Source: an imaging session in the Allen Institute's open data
# Flash-sensitive cells in mouse visual cortex burst when a hard-running mouse rests

This mouse ran 1.8 km in 74 minutes. About every seven minutes she eased off for half a minute, and in those rests a small group of neurons deep in her visual cortex fired together in half-second bursts. Most of these cells answered the striped patterns on the screen only weakly. They were driven far harder by a flash of uniform light, shown just 35 times, and no flash was present when they burst.

The experiment was built to ask something else: whether visual cortex signals that a familiar sequence has been broken. Here the answer depended on depth. A few cells near the surface doubled their response to a pattern shown out of turn. Deeper cells driven by that pattern responded about equally, on average, whether or not it was expected.

## The circuit and the experiment

Primary visual cortex (V1) receives the eye's signals through the thalamus. The neighbouring lateromedial area (LM) is one of its main targets and sends feedback to it. Predictive-coding theories propose that such circuits compare their input with an expectation, and that the upper layers pass on the difference.

The mouse was a five-month-old female, head-fixed on a running disc, with no task or reward. Her neurons, excitatory and inhibitory alike, could express the calcium indicator jGCaMP8s, confined to the cell body. Two-photon imaging followed 1,044 cells in V1 and 845 in LM, about eleven times a second, at nominal depths near 60, 200, 310 and 385 µm. The top planes were full of cell bodies and probably lay in upper layer 2/3. "Middle" below means the central two planes and "deep" the lower two; their layers are uncertain. Response sizes are percentage changes in fluorescence.

For 28 minutes she watched four drifting gratings, at 90°, 45°, 0° and 45°, followed by grey. Each item lasted 0.27 s and the cycle ran 1,248 times. The third item was occasionally replaced by a 90° grating, a 45° grating, a blank or the flash, 35 times each. The protocol calls that last replacement a halt, but it had no stripes. Judging by its settings and by stray light reaching the microscope, the whole screen brightened and dimmed again. Other blocks showed gratings in random order, small patches and a movie. This was listed as the first session of its series, so the sequence was presumably new to her.

All measurements below come from this one session. Other work and guesses are marked as such.

## 1. Gratings drive many cells, but few strongly at any moment

Cells began responding 70 to 90 ms after a grating appeared, and 65% distinguished among its 14 directions. Tuned cells were scarcest in the top planes (46% in V1, 38% in LM) and commonest near 310 µm (85% and 80%). A single presentation carried enough information to identify the direction 86% of the time from V1 and 78% from LM, against 7% by chance.

Large calcium events were nevertheless rare. The median cell produced 1.7 a minute, typically 30% in size and half a second wide, and the busiest tenth of cells produced 40% of them. A typical grating raised only 1 to 2% of cells clearly above the noise. Imaging misses many single spikes, so the likely picture is widespread weak firing with a few cells firing hard. Narrow tuning and local inhibition are the usual explanations for such sparseness.

## 2. Some cells, especially in LM, prefer a flash to full-screen gratings

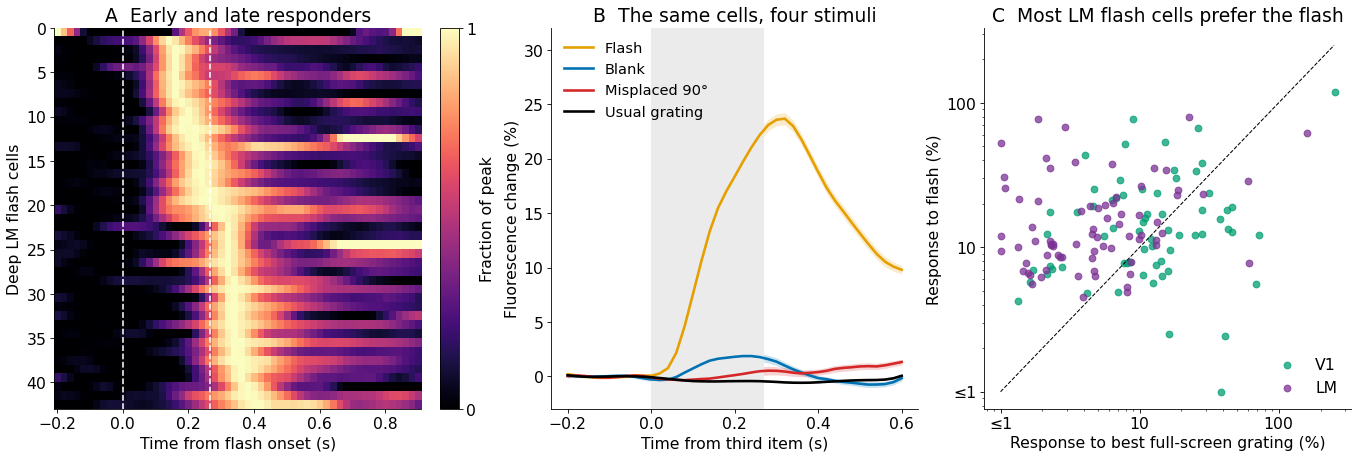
The flash excited about 140 cells, 7% of the total, at least five percentage points more than either the usual grating or a blank did. Ordinary trials tested the same way yielded at most one such cell. Flash cells occurred in every plane, most often in LM near 310 µm, where they made up 15%.

They responded about equally strongly in the two areas, but differed in how well gratings drove them (panel C). In LM, 64 of 75 responded more to the flash than to their best full-screen grating, with median responses of 12% and 5%. In V1, 36 of 66 did so, and the medians were close, at 13% and 12%. The LM cells were not unusually blind to stripes. Their neighbours answered gratings just as weakly, and about 60% of both groups were tuned for direction.

The 43 flash cells of deep LM were not general detectors of surprise. They averaged 18% for the flash, 1% for an unexpected blank and 0.3% for the misplaced 90° grating (panel B).

Twenty of these 43 peaked early, around 0.20 s after onset, and 23 peaked late, around 0.34 s (panel A). A plausible reading is that the first group answers the brightening and the second the dimming, since the late cells ignored the return of the stripes after a blank. One extreme cell responded to all 35 flashes, by 81% on average, while isolated gratings of every direction pushed its fluorescence down.

Repetition affected the depths differently. From the first dozen flashes to the last, flash cells in the top planes weakened from 25% to 19%. Those in deep LM held steady, at 17% and then 19%.

Some screen light leaked into the microscope during the flash, but the leak was immediate, widespread and only 2 to 3% in size. The flash cells started about 0.1 s later and outlasted it.

Other work shows that mouse V1 carries mean luminance alongside pattern (eNeuro, 2026; PMC12893793). My guess is that some LM flash cells pool light over large regions, so that the bright and dark bars of a grating cancel. That cannot hold for all, since 12 of the 43 deep cells were excited by small striped patches at particular places on the screen. The full-screen gratings also came in only one stripe width, and because the flash was always rare, its novelty may have contributed.

## 3. The same cells burst together during rests

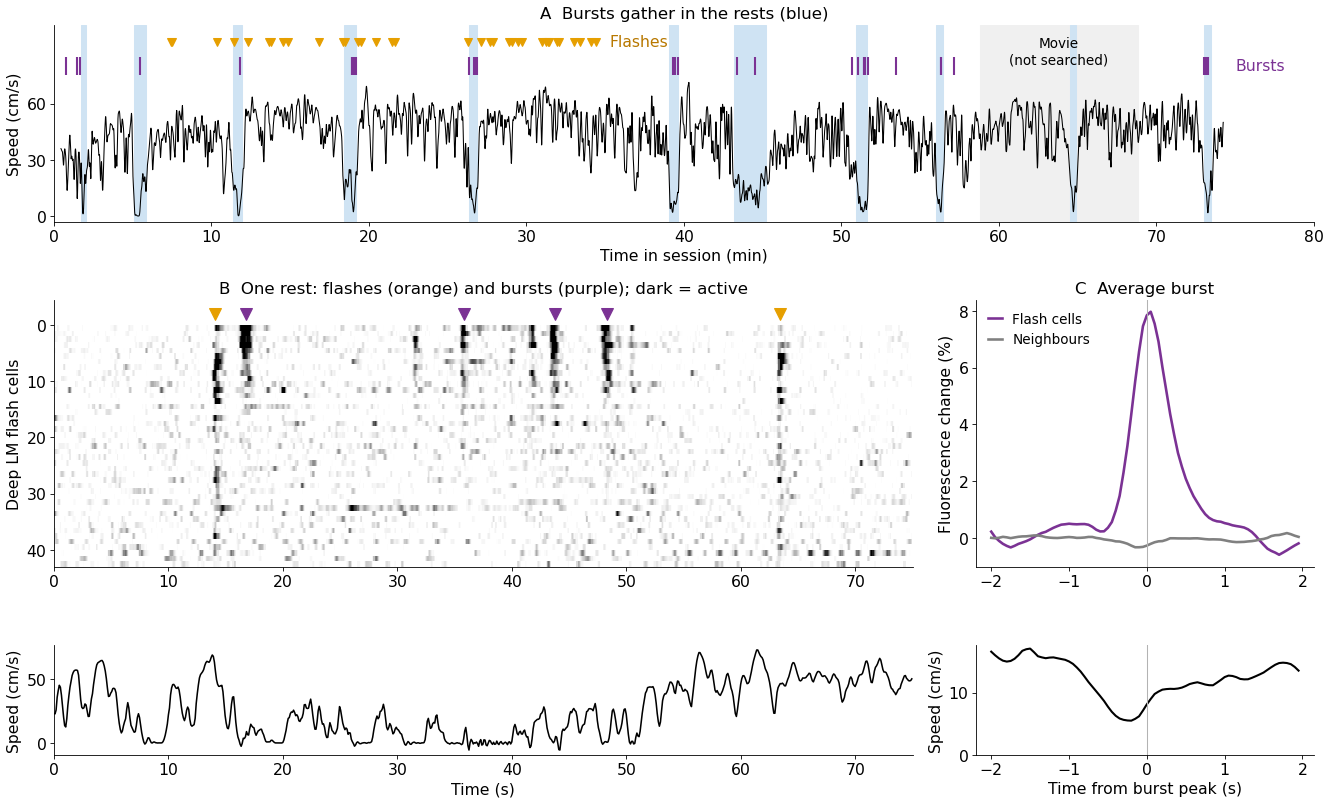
The mouse was moving 93% of the time, at a median speed of 46 cm/s. She took eleven rests, spells of slow and stuttering movement with a median length of 34 s.

In the 62 minutes free of flashes and the movie, the deep LM flash cells produced 31 bursts, moments when at least a quarter of them were strongly active together; a looser cut-off finds more. A burst lasted about 0.5 s and reached 40% of the size of the flash response. Equally active sets of neighbouring cells almost never did this, averaging fewer than 0.1 bursts over the same period. The group had a stable core: 12 cells joined more than half of the bursts, while 16 hardly ever took part.

Bursts were tied to behaviour. Twenty-seven of the 31 came when the wheel had dropped below 10 cm/s, where chance would place about three. They occurred 3.1 times a minute within rests and 0.16 times a minute outside them. On average the wheel was slowest 0.2 s before the burst peaked (panel C). Slowing alone was not enough, however. Only 2 of 227 abrupt decelerations from a fast run were followed by a burst.

The event reached well beyond deep LM. In the other six planes, which played no part in identifying the bursts, 110 cells rose clearly with them, against about three at other slow moments. Only 17 of these were flash cells, but flash cells were favoured. In V1 they rose 2.6 times as much as other cells, and in upper LM about five times as much or more. Such selectivity across separate fields of view is hard to explain by movement of the brain. Nor were the bursts a replay of the flash, since four occurred before the first flash was shown.

My best guess is that the mouse made her own flashes. A blink, or a paw sweeping over the eye during grooming, would darken and brighten the whole retina, and a runner must slow down to groom. In human early visual cortex, a blink produces much the same dip and rebound as a brief gap in the picture (eLife, 2016; PMC5102580).

One result counts against a simple version of this idea. V1 cells kept following the gratings during bursts, at 84% of their usual strength, compared with 76% at other slow moments. The eye was therefore not covered for long. A quick blink remains possible, as does a sudden eye movement or an internal signal that favours these cells. The eye and face were filmed, but the video was not available here to decide.

## 4. Cells near the surface amplify a grating shown out of turn

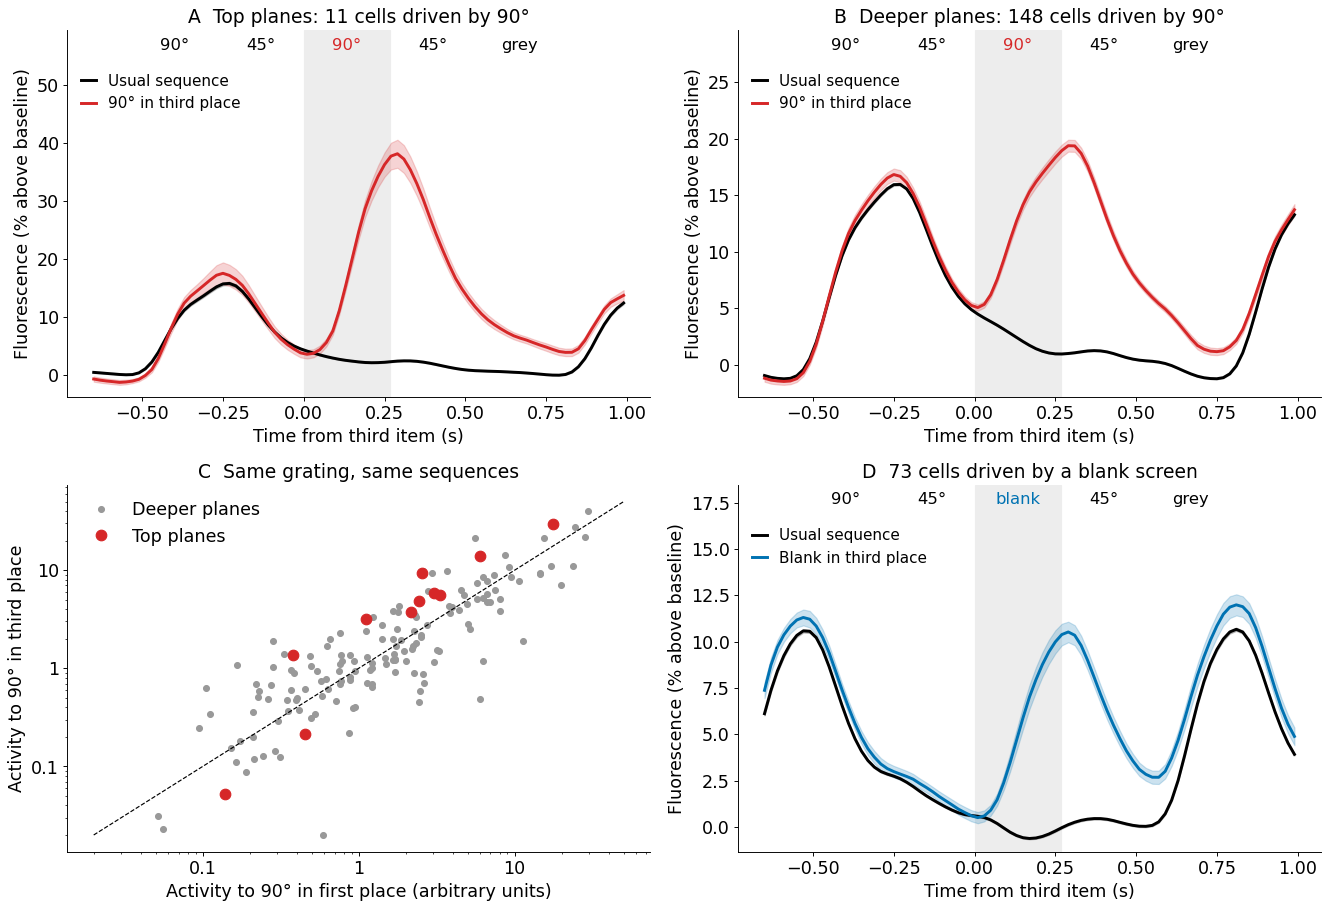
The 90° replacement offers a direct comparison, because the identical grating had opened the same sequence half a second earlier. A cell that simply reports the screen should respond about equally both times.

Below the top planes, that is what happened on average. The 148 cells driven by 90° gave 0.98 times as much activity the second time, after allowing for lingering calcium (95% interval 0.82 to 1.16; panel B). Middle-depth V1 leaned slightly upward, at 1.2, and the rest leaned downward, at 0.8. About one cell in ten responded reliably more, and as many reliably less.

The 11 such cells in the top planes, nine of them in LM, gave 2.0 times as much (interval 1.5 to 3.3; panels A and C). Eleven is few, but the effect also showed in the average of all 188 top-plane LM cells. That population rose 2.4% for the misplaced grating, 1.0% for the same grating in first place, and hardly at all for the usual third item. The misplaced grating won in 30 of 35 trials. A smaller difference remained without the ten largest contributors.

Other planes were less clear. The top of V1 rose about as much for the usual third item (1.4%) as for the misplaced one (1.5%). LM near 310 µm showed a weak excess over first place in its overall fluorescence (1.5% against 0.8%), so the boundary with depth may not be sharp.

The simpler explanations fit poorly. When gratings came in random order, top-plane cells responded about as usual to a direction repeated after one intervening item. Nor did they respond more after a 45° turn than after grey (ratio 0.94). Within the sequence, the expected second appearance of 45° raised their response only about 1.1-fold. The misplaced grating also beat the same grating in random order by 1.9-fold. Running speed did not change measurably after it.

The signal had limits. Neither the blank nor the 45° replacement, which merely continued the preceding direction, raised average top-plane activity while it was on screen. The effect was present in the first third of the block and did not reliably grow. Any learning would have had to be fast.

Electrical recordings in mouse V1 have likewise placed enhanced responses to oddball stimuli in layer 2/3 (Gallimore, Ricci and Hamm, 2023 preprint). A study of multi-day sequence learning, however, found no significant layer 2/3 error response to substituted items (Knudstrup, Martinez and Gavornik, 2024 preprint). The cells here behave as though their ordinary tuned response were multiplied when it comes at the wrong time. Feedback onto dendrites in layer 1, or a brief release from inhibition, could do that. This recording tests neither.

## 5. Cells that answer a missing grating answer any blank

When the third grating was omitted, overall activity fell, but some cells became active at just that moment. They could easily be mistaken for cells signalling a failed prediction.

The sequence supplies its own control, the scheduled grey that ends every cycle. Seventy-three cells responded to blanks in the random-order block, and 57 of them lay in the deep planes. They responded to the surprise blank 1.00 times as strongly as to the scheduled one (interval 0.91 to 1.10; panel D above). Across cells, the two responses correlated at about 0.9. Cells chosen specifically for responding to the omission did only slightly better, at 1.16 times.

The probable mechanism is release from suppression: gratings hold these cells down, and they rebound when contrast disappears. Even the most striking exception, a V1 cell that peaked at about 160% on omission trials, fired mainly as the next grating appeared. Knudstrup and colleagues did find extra activity at omitted items after days of training. Half an hour of exposure produced little sign of it here.

## 6. Cells register braking but do not foretell it

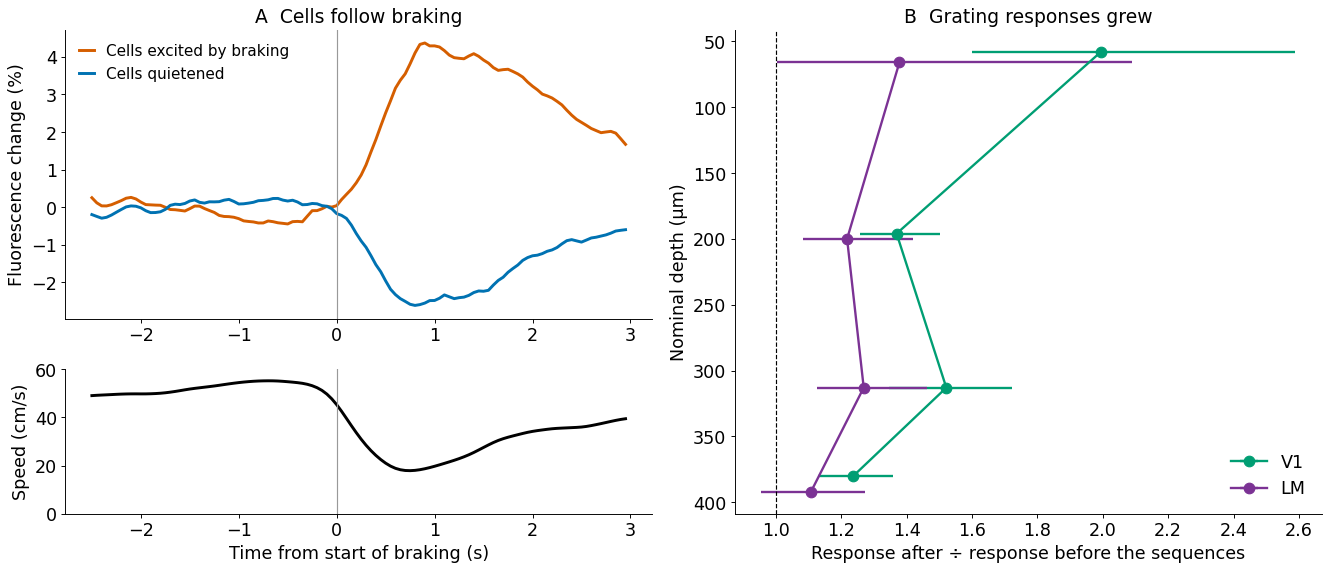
Apart from her rests, the mouse braked abruptly 227 times, from about 51 cm/s to below 15, and usually soon sped up again. Over a third of the cells responded: 13% became more active and 23% less. V1 leaned towards suppression, with 26% down and 9% up, while LM was balanced, at 19% and 18%. This area difference narrowed considerably once fluctuations shared by a whole plane were discounted. Most changes were small, and only 75 cells shifted by more than 5%.

The cells followed the wheel (panel A). Suppressed cells reached half their change about 0.2 s after speed did, and excited cells about 0.3 s after. Between 0.8 and 0.3 s before braking, the whole population could not distinguish an impending brake from continued running at the same speed. It scored 0.52, where 0.5 is chance and 1 is perfect. The score reached about 0.6 in the last 0.3 s, when the wheel was already slowing, and 0.95 between 0.3 and 0.8 s afterwards.

Speed also scaled vision. Grating-driven activity in middle-depth V1 rose steadily from 0.73 of its average at a standstill to 1.14 above 60 cm/s. Running is well known to raise visual gain. Here the rise continued up to a sprint in V1, but levelled off by about 30 cm/s in LM. The timing suggests that these areas receive news of a movement already under way, perhaps through neuromodulators, motor feedback or accompanying eye movements. Some of the lag belongs to the indicator.

## 7. Half an hour of repetition did not wear responses down

An identical series of isolated gratings was shown before and after the sequences. Fatigue would predict weaker responses afterwards, especially to the three repeated directions. Instead, 866 tuned cells responded 1.37 times as strongly to their preferred direction. Growth ranged from 2.0-fold at the top of V1 to 1.1-fold at the bottom of LM (panel B).

This is poor evidence of learning. Cells preferring the repeated directions grew 1.31-fold, and cells preferring unrelated directions grew 1.35-fold. The mouse also ran faster the second time, and matching her speed reduced the growth to between 1.1- and 1.7-fold across planes.

The focus drifted as well, by 2 to 12 µm over the session and most in the top planes, so the apparent depth gradient is suspect. Cells that brightened tended to gain most. Yet cells of stable brightness still grew 1.45-fold, and even those that dimmed grew 1.12-fold. A general rise in responsiveness, perhaps from changing arousal, probably combined with an optical effect. Neither can account for the response to the misplaced grating, which was compared with a response only half a second earlier.

## What this session suggests

Three groups of cells responded conspicuously when the sequence broke, apparently for three different reasons. Flash cells answered a change in light. Blank cells answered the loss of contrast. Only the third group, a few tuned cells near the surface and mostly in LM, consistently responded more to the same image when it came out of turn.

These conclusions rest on one unusually active mouse, with cell types unidentified. The V1 and LM fields also viewed parts of the screen about 30° apart, so differences between the areas are provisional. The bursts make the most direct prediction. If they are self-made flashes, they should coincide with blinks or grooming on video and vanish in darkness.

